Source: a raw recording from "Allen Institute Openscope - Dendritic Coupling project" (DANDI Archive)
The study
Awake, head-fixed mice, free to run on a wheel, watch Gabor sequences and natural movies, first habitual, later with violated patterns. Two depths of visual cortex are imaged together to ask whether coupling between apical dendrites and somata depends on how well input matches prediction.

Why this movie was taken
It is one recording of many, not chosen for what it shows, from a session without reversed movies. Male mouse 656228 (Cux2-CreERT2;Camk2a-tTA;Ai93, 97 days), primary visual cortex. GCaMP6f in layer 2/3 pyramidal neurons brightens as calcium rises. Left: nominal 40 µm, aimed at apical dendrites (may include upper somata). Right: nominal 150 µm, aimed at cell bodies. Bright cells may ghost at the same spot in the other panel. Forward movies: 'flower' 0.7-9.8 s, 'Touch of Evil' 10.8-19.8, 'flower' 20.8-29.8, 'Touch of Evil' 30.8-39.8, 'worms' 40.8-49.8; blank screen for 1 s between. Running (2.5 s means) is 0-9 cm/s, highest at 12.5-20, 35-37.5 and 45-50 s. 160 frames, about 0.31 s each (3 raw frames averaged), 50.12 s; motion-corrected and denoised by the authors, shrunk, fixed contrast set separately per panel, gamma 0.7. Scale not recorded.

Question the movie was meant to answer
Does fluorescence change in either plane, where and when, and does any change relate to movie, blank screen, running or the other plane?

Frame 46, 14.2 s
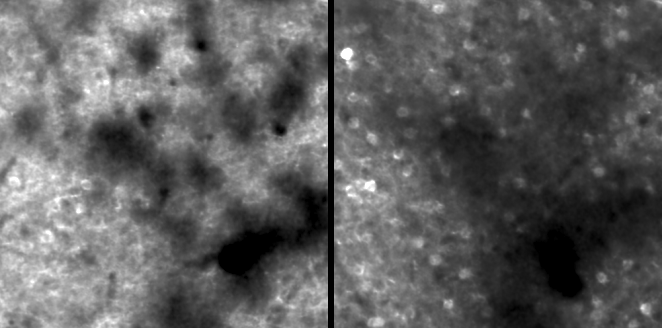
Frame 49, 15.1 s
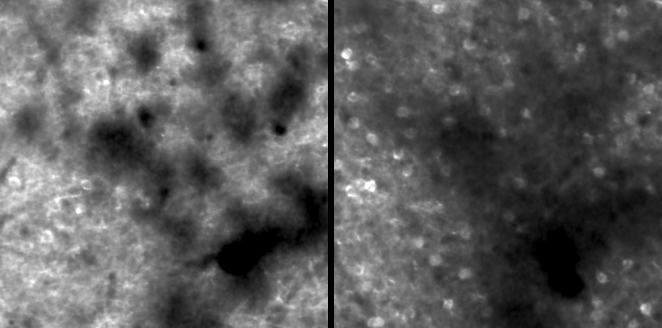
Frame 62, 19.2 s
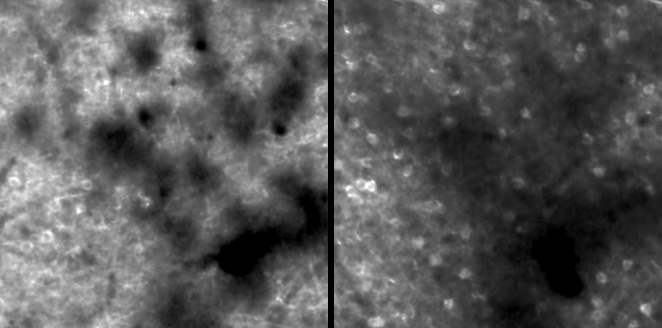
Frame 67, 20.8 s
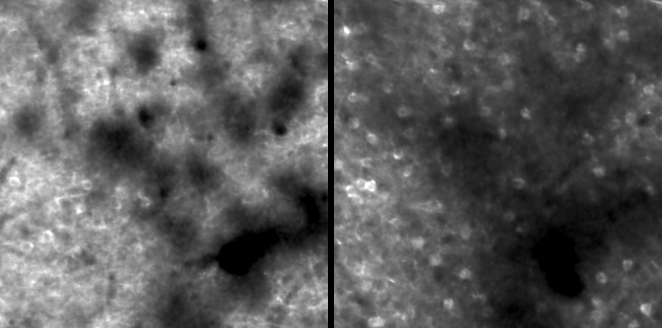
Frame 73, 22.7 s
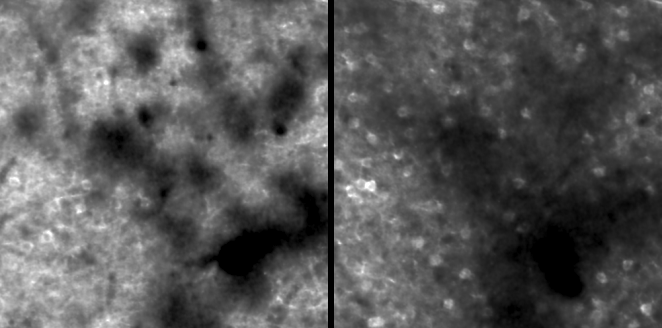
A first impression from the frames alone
Three distant neurons fire in a repeated order at near-fixed delays, across different films. In presentations 2 and 3 the same order appears: the upper-left cell (14.2, 24.3 s), then the right-edge cell (17.3, 27.4 s), then the edge-cut cell (19.2, 29.6 s). The first two steps recur at 34.4 and 37.2 s, and the last cell alone returns at 49.2 s. Delays from onset are about 3.4-3.6, 6.4-6.6 and 8.4-8.8 s even though films alternate, so a film-content code does not easily explain it. Inference: a population sequence coding elapsed time or trial phase, a feature shared by the films, or a slow rhythm near the 10 s trial length. The cells were picked after viewing, so chance is a real alternative.

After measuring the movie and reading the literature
Three cells repeat a firing order; cause unproven
Three visual-cortex cells fire in the same order at nearly the same times in two film showings and partly in two more, but they are silent in the first showing and do not repeat it on other days, so ordinary firing locked to film content or to running is more likely than a clock for elapsed time.

The firing is real. In the deep plane cell A flashes about 3.5 s, B about 6.5 s and C about 8.5 s after film onset. The full order occurs in 2 of 5 presentations (2 and 3), A and B in presentation 4, C alone in 5, and none in 1. They are 3 of 38 active cells; rotating whole presentations gives 0.05 such cells on average (p=0.0004), with a window set after viewing. Leaving them out, other cells weakly support shared timing among presentations 2 to 4 (uncorrected p 0.006-0.13). Frame averaging, denoising or splicing could not make it.

The cause is untested, because the session's other repeats, stimulus table and fine running traces are not here. What can be tested speaks against a clock for elapsed time. A clock should run in every trial, yet presentation 1, labelled with the same film as 3, has none of the cells. The same field two days earlier and five days later (registration 0.88 and 0.81) lacks the order in 0 of 2 movies: B is active at other phases, C is doubtfully matched, A is silent. Drift across days makes this moderate evidence.

Another mouse suggests an ordinary account. In rec_15985192, 12 of 13 cells active in both presentations 3 and 4 keep their film time although the labels say 'flower' and 'Touch of Evil'; this holds at nine threshold settings. Presentations 1 and 5 match each other (6 of 10), while 1 and 4, labelled alike, do not. Such separate classes are what film identity produces. I infer that some film labels may be wrong, here too. This rests mainly on one pair in one movie. In rec_15985240 (11/16 same-label against 4/9) and rec_15984904 (6/14 against 5/21) labels do predict matching, and no single shift repairs all movies. I put this account at 45%.

Running is a serious rival: bouts in this clip rise in the bins starting at 12.5, 22.5 and 32.5 s, in the presentations that hold A and B. The 2.5 s averages cannot exclude it. A feature shared by correctly labelled films, or chance, also remains.

Sparse, precise V1 firing episodes at fixed film times, with variable gain, are known (PMC8397750; PMC10619982). What remains is a warning to verify film identity before reading cross-film matches in these clips.

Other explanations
1. Running or arousal, about 15%. FOR: running rises in the bins starting 12.5, 22.5 and 32.5 s, in the presentations holding A and B, so running is itself near-periodic at 10 s. AGAINST: A is equally bright (though clipped) in the weak 22.5 s bout (3, 2 cm/s); running at 0-5 s (2, 3 cm/s) brings no A. Running is known only as 2.5 s means; image jitter is a weak proxy (r 0.28-0.55).
2. Correct labels and a feature or timing event shared by two films, about 15%. FOR: labels behave well in other3 and partly in other6. AGAINST: presentation 1 ('flower') lacks all three cells while 3 ('flower') has them; response variability could explain that.
3. Chance or post-hoc picking, about 10%. FOR: three cells, many patterns that could have been noticed, uncorrected pair tests. AGAINST: p=0.0004.
4. Elapsed time or trial phase, about 7%. FOR: tight phases across labels; a blank-locked cell exists in other3 (212,236), an ordinary offset response. AGAINST: all three silent in 1, A and B absent in 5 (B has only a weak event at its start); separate classes in other2 and other3; on day 95 B fires at phases 0.8, 2.0, 8.1, 9.3, 9.8, on day 102 at 4.3, 5.7, 5.6; C on day 95 at about 2.9, 5.5, 7.7. Day-to-day drift weakens the last point.
5. Slow 10 s rhythm, about 3%: not separable from the trial period here.
Remaining 5%: causes not considered.

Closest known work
Nearest: PMC8397750 (Xia 2021, opened in passages): V1 cells in awake mice answer repeated film clips in sparse episodes, precise in time and variable in gain. Same: brief bursts at fixed film time, with missed repeats. Differs: one identical clip and many repeats.
PMC10619982 (opened in passages): nearly all V1 cells have movie-fields, intact during immobility. Differs: one film and its scrambled version, spikes.
PMC10849505 (opened in passages): L2/3 V1 timing in learned grating sequences and in grey intervals, with no advantage for decoding elapsed time. Differs: no film-independent 10 s order.
PMC10212951 (opened in passages): stimulus-specific response order in monkey V1/V4; sub-second, static scenes.
PMC8397766 (abstract only): drift of film responses across days.
Left as new: only the cross-label agreement in 2-3 presentations of one clip, which is unproven because film identity is not verified.

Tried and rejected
Drift or spliced frames: rejected. Film identity from global brightness: inconsistent. Cross-day film templates: too few stable cells; the large other3-other5 match is probably driven by one blank-responsive cell, so not used. One-place label shift: fits other2, fails for main and other3. Pixel similarity in main (0.50-0.56 among presentations 2-4) is dominated by A and B, hence the leave-out test. Results against my reading: labels predict matching in other3 and other6; in other6 presentations 1 (T) and 3 (F) match in one direction only (p=0.0005, reverse p=0.10); other4 and other5 show matches among differently labelled reversed films, some of which may share footage.

